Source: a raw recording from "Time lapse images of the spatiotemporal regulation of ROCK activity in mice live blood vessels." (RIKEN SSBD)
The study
Subcutaneous arterioles of living mice were filmed by two-photon microscopy before and after focal laser ablation. Mice expressed FRET biosensors for ROCK (Rho kinase), ERK or PKA, or a calcium sensor in smooth muscle; some received fasudil, hexamethonium, atropine or PBS.

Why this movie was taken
It is one of several ROCK-sensor recordings with hexamethonium (ganglionic nicotinic blocker; dose unknown, presumably given beforehand), for comparison with control, PBS and atropine recordings. Top: total sensor fluorescence, grey, showing structure. Bottom: FRET/CFP ratio relative to baseline, blue 0.8, green 1.05, red 1.3 (higher = more ROCK activity), dimmed where weak, grey where saturated. Each panel is the same single optical plane, 145 x 36 µm, 0.284 µm/pixel. 39 frames, 5.01 s apart, 0 to 189 s. Frames 1-10 are baseline; 11-14 are black (no images), and ablation fell in this pause; imaging resumes at frame 15 (68 s). The saved target is 51% across and 77% down the field. The sensor is not specific to smooth muscle; there is no motion or focus correction, so shifts of several percent can be artefact. Ratios in burned tissue and flowing blood are unreliable.

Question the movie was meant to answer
With hexamethonium given, do vessel shape and ROCK-sensor ratio differ before and after laser ablation, and if so where and when?

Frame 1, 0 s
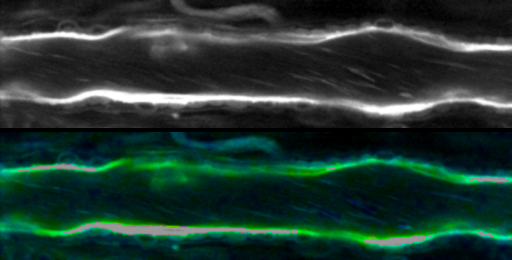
This is a living arteriole cut lengthwise, with blood running between two walls. In arterioles generally, endothelium lines the lumen and smooth muscle cells wrap around it, setting the calibre. Calcium drives myosin phosphorylation in the muscle, and ROCK sustains it by inhibiting myosin phosphatase, so tone holds without a large calcium rise. Here the bright, smooth inner layer is probably endothelium, which carries the sensor too, while the dimmer bumps and dark-centred profiles along its outer face are probably smooth muscle cells cut across, the dark centres perhaps nuclei.

Laser injury will strike near the middle of the lower wall. Hexamethonium should silence transmission through autonomic ganglia, so any constriction or ROCK change that persists would point to local signalling, or to nerve routes that bypass the ganglia.

For now the vessel is uninjured and open, its lumen roughly 15-20 µm wide and gently undulating, with no focal constriction. Slanted streaks in the lumen indicate moving blood. ROCK activity sits near baseline along the readable inner wall, and slightly lower in the outer cells, where the weaker signal makes the difference uncertain. Long stretches of the inner layer are saturated and cannot report ROCK, so the thin outer layer matters most. One frame cannot show how much resting tone remains.

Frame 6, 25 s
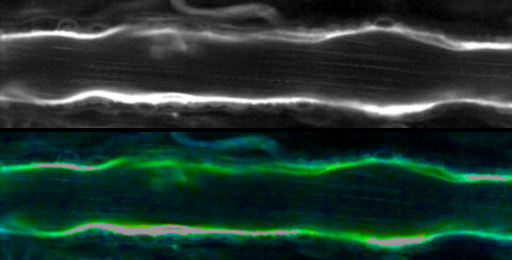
The arteriole holds a steady calibre under hexamethonium, with no wave of constriction or dilation over these 25 s. The two walls stay about 15-17 µm apart in the narrower stretches and a little over 20 µm at the wide bulge, so the earlier upper limit was slightly low. The inner layer of the lower wall ripples by a micron or so, but this comes and goes between frames and probably reflects pulse or tissue movement.

ROCK activity is also flat: the readable inner wall stays near baseline and the outer cells slightly below it. Smooth muscle may therefore be balancing kinase and phosphatase activity at a stable tone, though a relaxed vessel would look just as still.

Blood flow does vary. Cell streaks are steep at 0 s, nearly parallel to the vessel at 5 s, intermediate at 10-15 s and shallow again by 20-25 s. If line scanning draws these streaks, shallower ones mean faster cells, probably heartbeat pulsation sampled too sparsely to follow. With calibre constant, this vessel's own tone is unlikely to be the cause.

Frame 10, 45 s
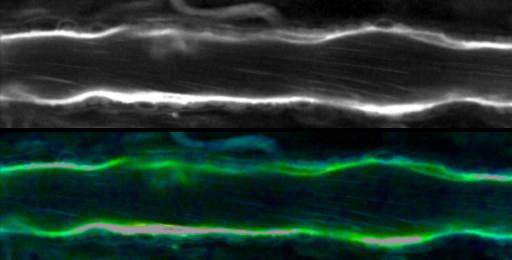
The arteriole reaches the end of its baseline with its tone unchanged. The walls stay about 15-16 µm apart in the narrow stretches, including opposite the planned injury site, and nearly 22 µm apart at the bulge. Over 45 s there is no slow narrowing and relaxing of the kind arterioles often show as vasomotion, although a rhythm faster than about 10 s would be undersampled. The muscle probably holds a steady level of contraction, whether or not hexamethonium has lowered it.

ROCK activity remains near baseline. Higher-ratio flecks beside the saturated lower wall flicker from frame to frame and do not spread, so they are no sign of activation. Blood keeps flowing, its streaks again varying in slope, while the hazy body under the upper wall stays put. It is therefore probably attached to the wall, perhaps as an adherent cell or wall tissue partly out of focus.

The target falls on the bright inner layer, so the laser may hit endothelium as well as muscle. Sustained narrowing or a spreading ratio change beyond the burn would stand out against this baseline.

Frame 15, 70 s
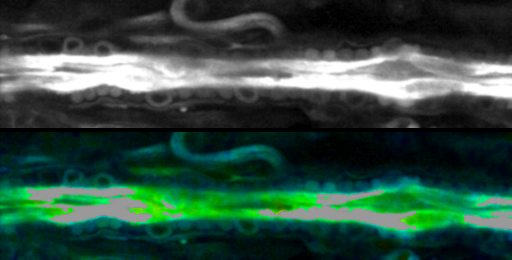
The arteriole has clamped down along the whole field during the blank interval that contained the ablation, so hexamethonium did not prevent a strong narrowing. Measured across its outer edges, the bright tube has shrunk to about half, from roughly 18-25 µm to 8-12 µm along most of its length, and to about 15 µm at the bulge. Only slits and a small pocket of lumen remain. Flow streaks have vanished, so flow has probably fallen sharply.

Along both outer faces, smooth muscle cells now stand out as rounded, thicker profiles, as expected of cells that have shortened around the vessel. Inside them, the presumed endothelium is crowded into bright folds. An upstream closure that removed pressure could have added passive recoil. Some focus shift is likely, but a grazing section would not show cut muscle on both sides.

The readable outer cells show no clear rise in ROCK ratio, and the inner layer is largely saturated. Contraction may therefore have been triggered by calcium, probably spreading through coupled cells or local nerves, though its onset and spread were not recorded.

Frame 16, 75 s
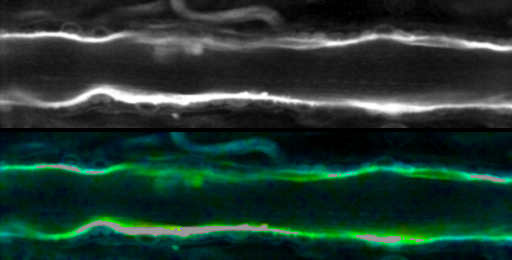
The arteriole reopens within one 5 s interval: its outer width springs back from about 8-12 µm to 17-23 µm, and a lumen of roughly 13-16 µm reappears in the narrow stretches and nearly 20 µm at the bulge. Reopening is not complete, since the middle of the field is still 1-3 µm below baseline. Both walls move outward and push the neighbouring tissue aside, while the folded inner layer stretches back into a thin line and the outer muscle profiles flatten. Blood probably refills the lumen, which shows faint streaks nearly parallel to the vessel.

So abrupt a reopening could mean muscle relaxing against returning pressure, or an upstream closure having let this segment recoil and then refill.

The readable wall stays near baseline and the outer cells slightly below, so this movie gives no sign that ROCK locked in tone. At the target the inner wall remains continuous, with small knobs facing the lumen, perhaps damaged endothelium or adherent platelets. The hazy body under the upper wall is back, supporting attachment.

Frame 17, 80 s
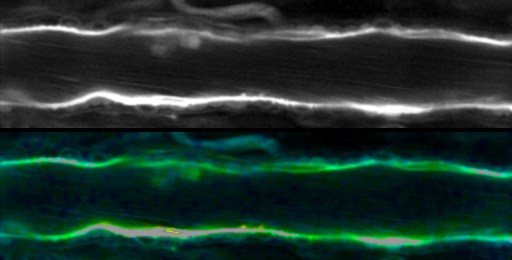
The arteriole keeps dilating, but more slowly. The lumen gains about 2.5 µm, to roughly 17 µm in the narrow stretches and 22 µm at the bulge, matching or slightly exceeding baseline. Most of the movement is in the upper wall, which closes the gap to a neighbouring fibre-like structure that barely moves, so the vessel itself widens rather than the whole field shifting. The smooth muscle is probably finishing its relaxation as pressure restretches the wall, although a small focus change could add a micron or so.

Blood is clearly flowing, with distinct, gently slanted streaks across the whole lumen, so no clot blocks this plane. Their steeper angle than at 75 s falls within the baseline variation.

ROCK activity stays near baseline in the readable inner wall and slightly below it in outer cells, so reopening brings no clear drop, just as narrowing brought no clear rise. The knobs at the target look smaller, and their higher-ratio flecks border saturated, possibly burned tissue, so they are not evidence of activation.

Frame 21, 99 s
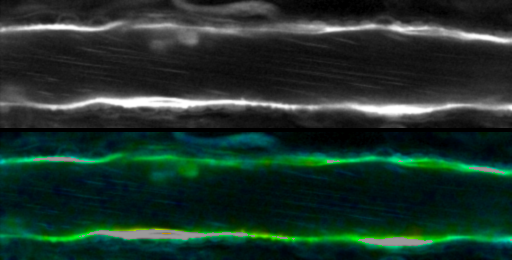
The arteriole overshoots its baseline: the muscle in its narrow stretches keeps relaxing, so the lumen there gains 2-3 µm more and reaches roughly 19-20 µm, well above the original 15-16 µm. The bulge gains only about 1.5 µm, so the vessel becomes a more even tube. Both walls contribute: the inward hump of the lower wall flattens by about 2 µm, the outer muscle profiles thin, and the upper wall carries the attached hazy body outward and nudges the fibre-like structure. This slower phase resembles post-occlusion dilation in other vessels, driven by falling myogenic tone, metabolites or endothelial nitric oxide, none of which is measured here.

Blood moves on without a break, although the steeper, partly blob-like cell traces at 85-90 s suggest brief slowing before streaks lengthen again.

The ROCK ratio now rises in one place. From 85 to 94 s the lower wall at the target climbs to about 5% above its own baseline, over roughly 16 µm, and is still raised at 99 s. The opposite wall stays near baseline. The rise is local and begins after reopening, so it cannot explain the narrowing. The wall there also dims, so ROCK activation in injured cells and an optical effect of the burn both remain possible.

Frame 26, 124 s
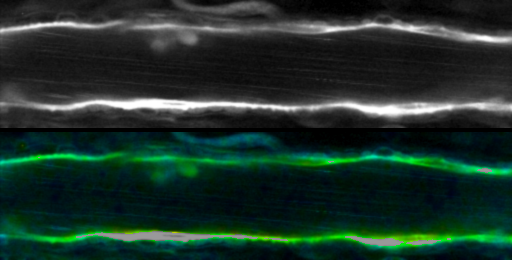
The arteriole settles onto a dilated plateau. Its fast reopening and slower relaxation have nearly run out: the narrow stretches hold near 20-21 µm, and the wide ones gain at most about 1 µm, little more than focus drift could produce. The smooth muscle is therefore neither regaining its original tone nor constricting again. The outer muscle profiles stay flat along both walls, probably held stretched by restored pressure while dilator signals or low myogenic tone persist.

Blood keeps crossing the whole lumen in long streaks, which alternate between shallow and steeper but are mostly shallow, suggesting brisk pulsatile flow. The two-lobed hazy body stays on the upper wall despite that flow, and the wall at the target remains continuous, with no growing plug or visible leak; the knobs there have shrunk away.

The wall at the target stays about 5% above its baseline ROCK ratio, on both its luminal and its outer side, and the stretch just downfield now reads about 2% higher. The opposite wall remains near baseline. A local change in injured cells that outlasts the dilation's onset would fit, but laser-altered fluorescence would too. A separate higher rim at the bulge hugs saturated signal and is weaker evidence.

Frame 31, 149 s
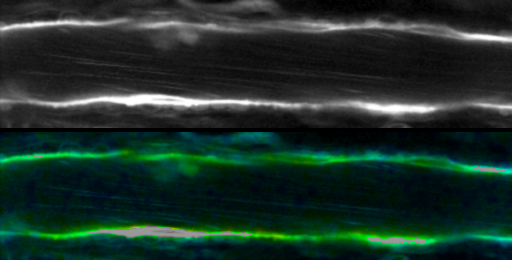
The arteriole stays dilated, with its smooth muscle still not rebuilding baseline tone about 80 s after imaging resumed. The narrow stretches hold near 20-21 µm. The wide stretches lose less than 1 µm, but the hazy body and the fibre-like structure blur and the inner layer near the right-hand end of the upper wall separates into strands, so focus drift is likelier than early constriction. Sustained low tone could reflect a lasting dilator signal or impaired contraction after injury; the movie cannot separate these.

Blood still crosses the full lumen in long, gently slanted streaks, with steeper traces briefly near the lower wall at 129 s. The wall at the target stays continuous, with no plug in this plane.

The ROCK ratio separates two places. The higher rim at the bulge fades from 129 s, as a passing focus or saturation effect would. The wall at the target does not fade: it holds about 6% above its baseline, while the opposite wall stays within about 1-2% of its own. A change this local and lasting is unlikely to be field-wide drift, but the same stretch keeps dimming, so injury to the cells or their sensor could produce it without more ROCK activity. The remaining high-ratio flecks flicker inside or beside saturated wall.

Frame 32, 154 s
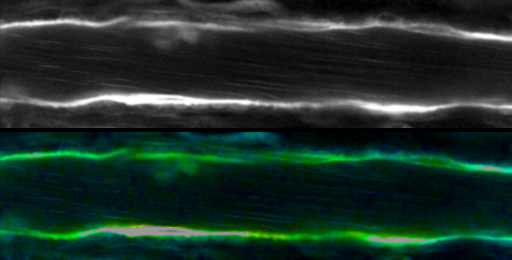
The arteriole stays dilated, and its muscle shows no return of tone. Averaged along the field, the lumen is unchanged from 149 s. Beneath the left part of the upper wall, a short stretch narrows by little more than half a micron while its neighbours widen by as much, and the whole vessel shifts slightly sideways. Ripples this small came and went at baseline, so pulse or tissue movement explains them better than contraction. The outer cells, probably smooth muscle cut across, keep their flattened outlines.

Blood still crosses the whole lumen in many gently slanted streaks, and the wall at the target stays continuous.

The ROCK ratio does not follow these ripples. The wall at the target remains about 6-7% above its own baseline, the readable wall opposite stays near baseline and outer muscle elsewhere slightly below it. That local excess still lies in possibly burned, dimming wall, so it cannot be read as ROCK activation with confidence.

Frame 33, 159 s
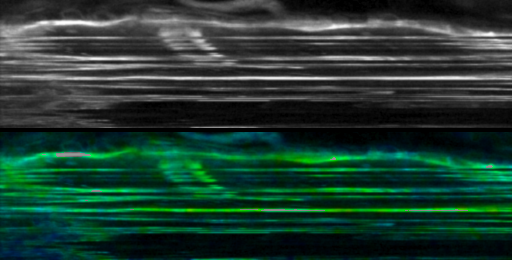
The animal or its skin probably moves abruptly during this scan, dragging the arteriole through the imaging line, so the frame shows tissue displacement rather than a vascular response. The upper wall, scanned first, stays roughly in place; below it, the attached hazy body is pulled into a stepped diagonal about 10 µm along the vessel. Full-width stripes cross the lumen, as if wall were being caught repeatedly, and the lower wall is lost. A deep breath or a twitch of the thin skin muscle could do this. Hexamethonium at ganglion-blocking doses largely spares nicotinic receptors on skeletal muscle.

Calibre, blood flow and the target's integrity therefore cannot be judged. The upper wall curves inward more near its left end, but that may be early displacement, so it is not evidence of returning tone.

The stripes read near baseline, as most of the wall did before, so nothing suggests a new change in ROCK activity. The next steady frames must show whether dilation persists.

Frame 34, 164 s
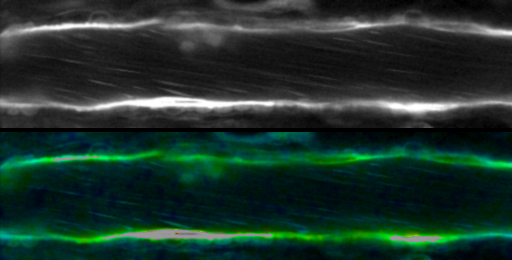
The arteriole comes through the jolt still dilated and flowing, which supports tissue movement rather than a vascular event at 159 s. Its average lumen matches that before the jolt, about 20-21 µm in the narrow stretches and roughly 22 µm in the wide ones. The tissue has not returned to its old place, however: both walls and the hazy body now lie about 7-8 µm further along the vessel. The hazy body keeps both lobes under the upper wall, so its attachment held. Blood streaks run slanted across the whole lumen, and no plug fills it.

Just left of the target site the inner layer of the lower wall looks thicker, over a scalloped row of dim profiles, probably smooth muscle cells cut across. This is a neighbouring stretch of wall carried there by the slide, not muscle rounding up as tone returns, and calibre has not fallen.

Followed to its new position, the injured stretch still reads about 4-5% above its baseline ROCK ratio, while the opposite wall stays close to baseline. The isolated high-ratio fleck lies beside a dark slit within saturated wall and carries no reliable ROCK information.

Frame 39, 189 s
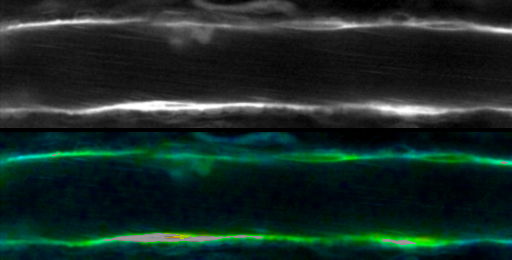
The arteriole ends the recording dilated, with no return of baseline muscle tone two minutes after imaging resumed. Its walls move further apart in every frame, by about 1.7 µm on average, most toward the two ends of the field (2-3 µm) and only about 1 µm at the target and bulge, leaving a lumen of about 21-23 µm. Outer muscle profiles beneath the lower wall fade and flatten. The muscle may be relaxing further, but the upper wall also slides back about 4 µm lengthwise, the tissue dims by some 15%, and lens-shaped gaps sharpen in the upper wall, so a depth change could account for part of the gain.

Blood crosses the whole lumen in streaks that turn nearly parallel to the vessel from 169 s, so cells probably move faster than at 164 s, though no faster than at several earlier times. No plug forms at the target.

ROCK ratio drifts down by about 2% in both the upper wall and the injured stretch, which ends only 2-3% above its baseline; such a shared fall suits a focus change. Under hexamethonium, then, brief narrowing and lasting dilation occurred without a field-wide ROCK change, leaving only a small local rise in possibly damaged wall. Whether the drug altered the responses cannot be told from this vessel alone.

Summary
This arteriole sets its calibre through encircling smooth muscle, in which calcium generally triggers contraction and ROCK helps sustain it. For 45 s under hexamethonium the vessel held steady, about 15-16 µm wide in narrow stretches and 22 µm at the bulge. When imaging resumed after ablation, it was constricted across the whole field (70 s): the bright tube, outer edge to outer edge, had fallen from about 18-25 to 8-12 µm along most of its length, probable muscle cells bulged outside it, the presumed endothelium was folded, and flow streaks were gone. By 75 s the lumen had reopened to within 1-3 µm of baseline and probably refilled. Its narrow stretches then passed baseline, reaching 19-20 µm by 99 s, holding at 20-21 µm and ending near 21-23 µm, with the muscle profiles flattened and blood flowing. Muscle relaxation and returning pressure probably combined. Tissue motion spoiled 159 s and shifted the field by 7-8 µm, but 164 s showed the vessel still dilated. No plug or leak appeared in this plane, and a two-lobed body stayed attached under the upper wall throughout. ROCK ratio stayed near baseline in most readable wall, with one small local rise at the target from 85 s.

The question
Partly. Vessel shape clearly differs: compare baseline (0-45 s) with field-wide narrowing at 70 s, reopening at 75-80 s and dilation from 99 to 189 s, greatest in the formerly narrow stretches. The black frames hide the onset and spread, so the order of events and the laser's causal role are inferred. ROCK ratio shows no field-wide change, including at 70 s, although much inner wall is then saturated and the outer muscle is dim. It does differ at the target: about 16 µm of the lower wall rises roughly 5% between 85 and 94 s, stays 5-7% up to 154 s, and ends 2-3% up, while the opposite wall does not rise. That follows reopening, lies in possibly burned, dimming wall and is not muscle-specific, so it is weak evidence of ROCK activation. Constriction occurred despite hexamethonium. A PBS recording and two other hexamethonium recordings of the set also resumed with field-wide narrowing but reopened more slowly, over about 20-30 s or longer, so narrowing is not peculiar to the drug. Hexamethonium alone dilates mouse ear arterioles and stops their vasomotion [PMC4188025]; its effect here cannot be judged without dose and more vessels.

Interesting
1. Dilation evened out the vessel: by 99 s narrow stretches had gained about 3-4 µm and the bulge about 1; by the end, about 5-7 and 2. Narrow segments may have carried more resting tone, while the bulge was already nearer its passive limit. Moderately confident; a depth change probably adds to the late gain. Test by measuring passive diameter in the same segments with a maximal dilator and z-stacks.

2. Narrowing spanned all 145 µm and largely reversed within 5 s. Coupled muscle cells relaxing together, or upstream closure followed by refilling, could explain it. The speed is well supported, the mechanism is not. Test with fast imaging of diameter, flow and muscle calcium upstream and downstream, with and without gap-junction blockade.

3. The ratio rise was confined to the injured wall and came after the vessel reopened. ROCK activation in damaged endothelium or muscle is possible; bleached or leaking sensor, or burn fluorescence, could mimic it. The local rise is fairly certain, its cause is not. Test with unsaturated detectors, a kinase-dead sensor, and fasudil.

